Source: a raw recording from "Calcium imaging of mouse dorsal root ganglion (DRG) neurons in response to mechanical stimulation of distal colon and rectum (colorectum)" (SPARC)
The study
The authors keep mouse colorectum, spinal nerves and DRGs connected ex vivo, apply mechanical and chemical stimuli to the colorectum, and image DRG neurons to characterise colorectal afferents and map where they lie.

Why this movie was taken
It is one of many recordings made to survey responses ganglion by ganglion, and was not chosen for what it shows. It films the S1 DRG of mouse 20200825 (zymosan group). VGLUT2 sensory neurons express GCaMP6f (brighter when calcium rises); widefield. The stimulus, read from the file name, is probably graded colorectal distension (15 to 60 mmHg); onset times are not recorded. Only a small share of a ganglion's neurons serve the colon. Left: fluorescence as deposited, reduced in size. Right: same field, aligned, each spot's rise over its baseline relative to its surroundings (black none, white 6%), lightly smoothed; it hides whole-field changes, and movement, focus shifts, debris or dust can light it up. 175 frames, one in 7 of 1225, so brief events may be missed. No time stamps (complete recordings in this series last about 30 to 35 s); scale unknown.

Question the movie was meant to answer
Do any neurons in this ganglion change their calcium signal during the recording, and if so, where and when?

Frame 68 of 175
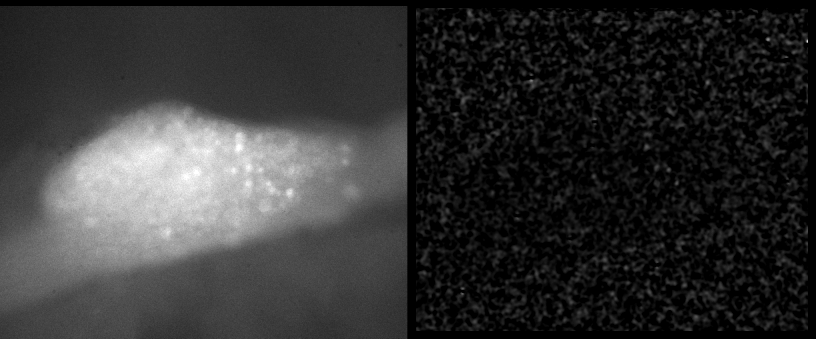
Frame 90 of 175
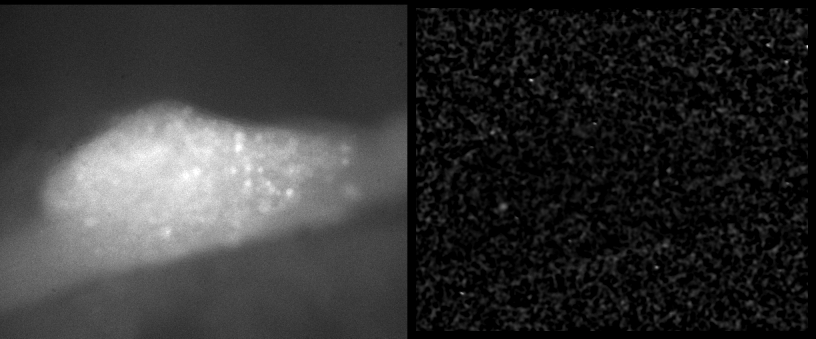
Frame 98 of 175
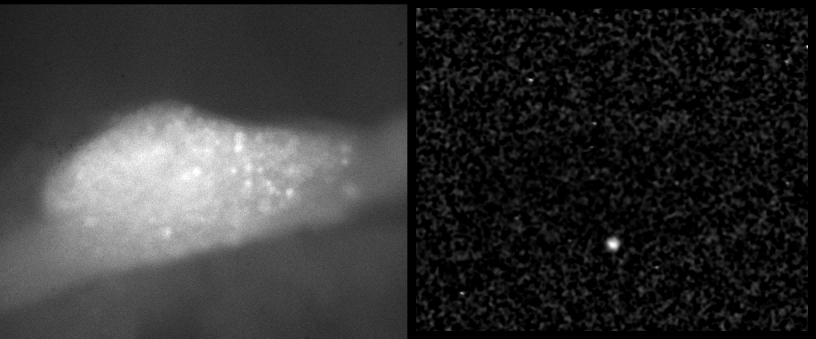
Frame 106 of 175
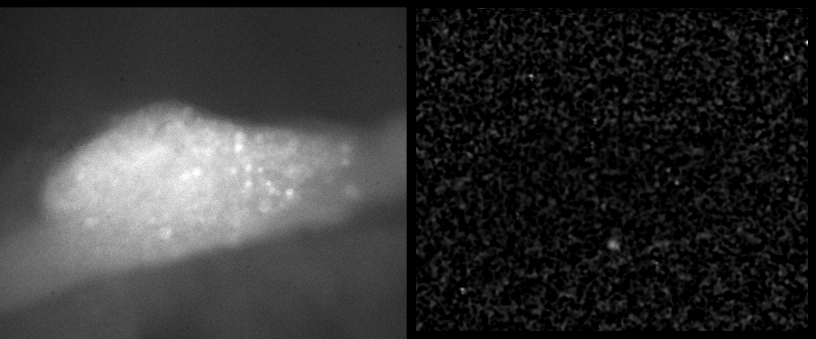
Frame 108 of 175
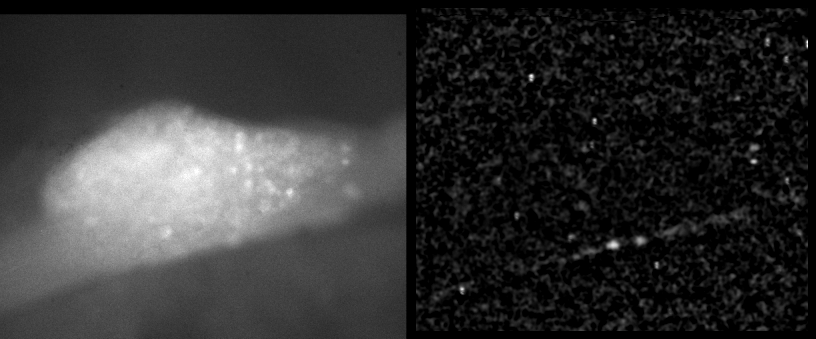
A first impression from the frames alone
One afferent seems to respond sooner and more strongly with each inferred distension step. The frames show this soma flickering weakly around frame 52 and at 64 to 65. It bursts strongly from about frame 93 and is bright again by frames 108 to 111. If steps begin near frames 40, 72 and 106, as the jolts and the four-step protocol suggest, it flickers 12 and 24 frames into the second step. It then bursts about 21 frames into the third and within a few frames of the fourth. Weak late firing that becomes strong immediate firing could mean rising pressure crossing threshold, wind-up of the ending, or sensitisation in a zymosan-group mouse. Step times are inferred, and the last onset coincides with the largest jolt.

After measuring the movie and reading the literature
One sensory neuron bursts; link to stretch unproven
One nerve cell in a mouse ganglion really does show bursts of calcium that are larger in later stretches of the colon, but they do not come steadily sooner, the third stretch's burst peaks after it ends, and two more rises come over 30 frames after the last stretch, so a link to stretch is unproven.

First, what could not be tested: there is no pressure log, no equal-pressure repeat and no proof that this cell serves the colorectum. Whether distension causes its activity is therefore open, and everything below concerns one neuron in one movie.

The neuron is real. Its flickers at frames 23, 52 and 64 match its later strong bursts in place and shape, and none of 400 control spots equals them. Bursts of 7-9% peak near frames 101, 110 and 125, and further rises follow at 161-175. The margin glows with tissue motion from frame 106, but the sharp peaks survive its subtraction, and the bursts at 101 and 161-175 occur when margin spots change by only about 0.3% or less.

Step times come from tissue displacement: jumps at 8, 40 and 106 in this movie, with step 3 and the releases borrowed from another mouse's recording. They fit the published 5-s steps if a frame is about 0.2 s. The first reader's guesses were nearly right.

The claim splits. 'Sooner' fails: delays are 14, 10, 21 and 1 frames, shorter in two of three comparisons. 'Stronger' holds for in-step maxima, three of three (1.6, 2.3, 4.9, 9.3%), but the third burst reaches 9.0% only after release, and step 4 falls to about 7% after motion correction.

Is the cell driven by the steps at all? Evidence points both ways. Six of seven rises start inside a step, though steps fill 57% of the movie (binomial p=0.12, circular shift p=0.046); only four of seven peak inside one (p=0.72), and an eighth, unfinished rise is outside. My first test of step locking (p=0.56) would reliably detect a regular four-step responder but can miss a weak high-threshold one, and it did not reach significance for another spot active in step 4. It should not be read as proof of independence.

In the other recording of this ganglion the spot shows no such bursts. An injected copy of the strong burst would have been visible even after 6-pixel blur; the flickers would not. Whether that recording is an independent run is likely but unproven.

I favour ongoing irregular bursting (about 45%) narrowly over a high-threshold afferent with delayed firing and after-discharge (about 40%); wind-up or sensitisation is about 10%, because step order and pressure are confounded. The authors warn that GCaMP6f size cannot measure sensitisation. Spontaneous DRG transients and baseline colonic nerve firing are published. What remains new is one more example in S1.

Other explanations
1) High-threshold colorectal afferent with delayed firing and after-discharge, or one following gut contractions (about 40%). For: 6 of 7 starts in steps, growth with step, rapid rise about 3 frames into step 4. Against: 21-frame delay and post-release peak in step 3, new rises at 161-175, no such bursts in the other recording. Needs a pressure or contraction record.
2) Wind-up or sensitisation (about 10%). For: activity higher after frame 93. Against: pressure rises with step number, so it is confounded; delays not monotonic. Needs equal-pressure repeats.
3) Motion or focus artefact for the bursts as a whole (under 5%). Explains the sustained margin glow at 106-131 and part of the soma signal then; not 94-104 or 162-175.
4) Pure pressure threshold alone (under 5%): late rises without a step are against it.

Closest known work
Nearest for the activity: PMC11017743 (opened, passages): spontaneous calcium transients in mouse L4 DRG in an inflammatory pain model, silenced by lidocaine. Same: irregular somatic transients. Differs: limb ganglion, in vivo, nerve block as proof.
Nearest for the stimulus: PMC6513768 (opened, passages): same laboratory, 791 colorectal afferents, 8.3% in S1, graded 5-s steps, used for threshold classes. PMC7991386 (opened): same rig and protocol.
PMC6990608 (opened, passages): mouse colonic nerve has baseline firing (8.3 spikes/s); repeated 60-s distension at 9-min intervals lowers peak firing 22%.
PMC3791392 (opened, passages): ongoing calcium discharge in stretched rectal afferent endings.
Left as new: only one S1 example of late bursting in this preparation.

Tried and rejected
Cannot be run here: alignment to the pressure log, equal-pressure repeats, zymosan against control, all 1225 raw frames.
Processing: all traces come from the deposited-fluorescence panel, not the relative-rise panel, whose clipping at white makes strong bursts look equal. Keeping 1 frame in 7 limits delays to about 1 frame (3-frame smoothing adds 1) and can miss brief firing, so a missed early event could change a delay. It cannot create bursts lasting 10 frames. Registration error could add to frames 106-131.
Rejected: noise (400 controls, template match), saturation (maximum 180), repeated frames, motion as sole cause. Withdrawn: calling frames 96-104 nearly still, and using p=0.56 as proof of no step link. Spot (172,204) is only a partial positive control.

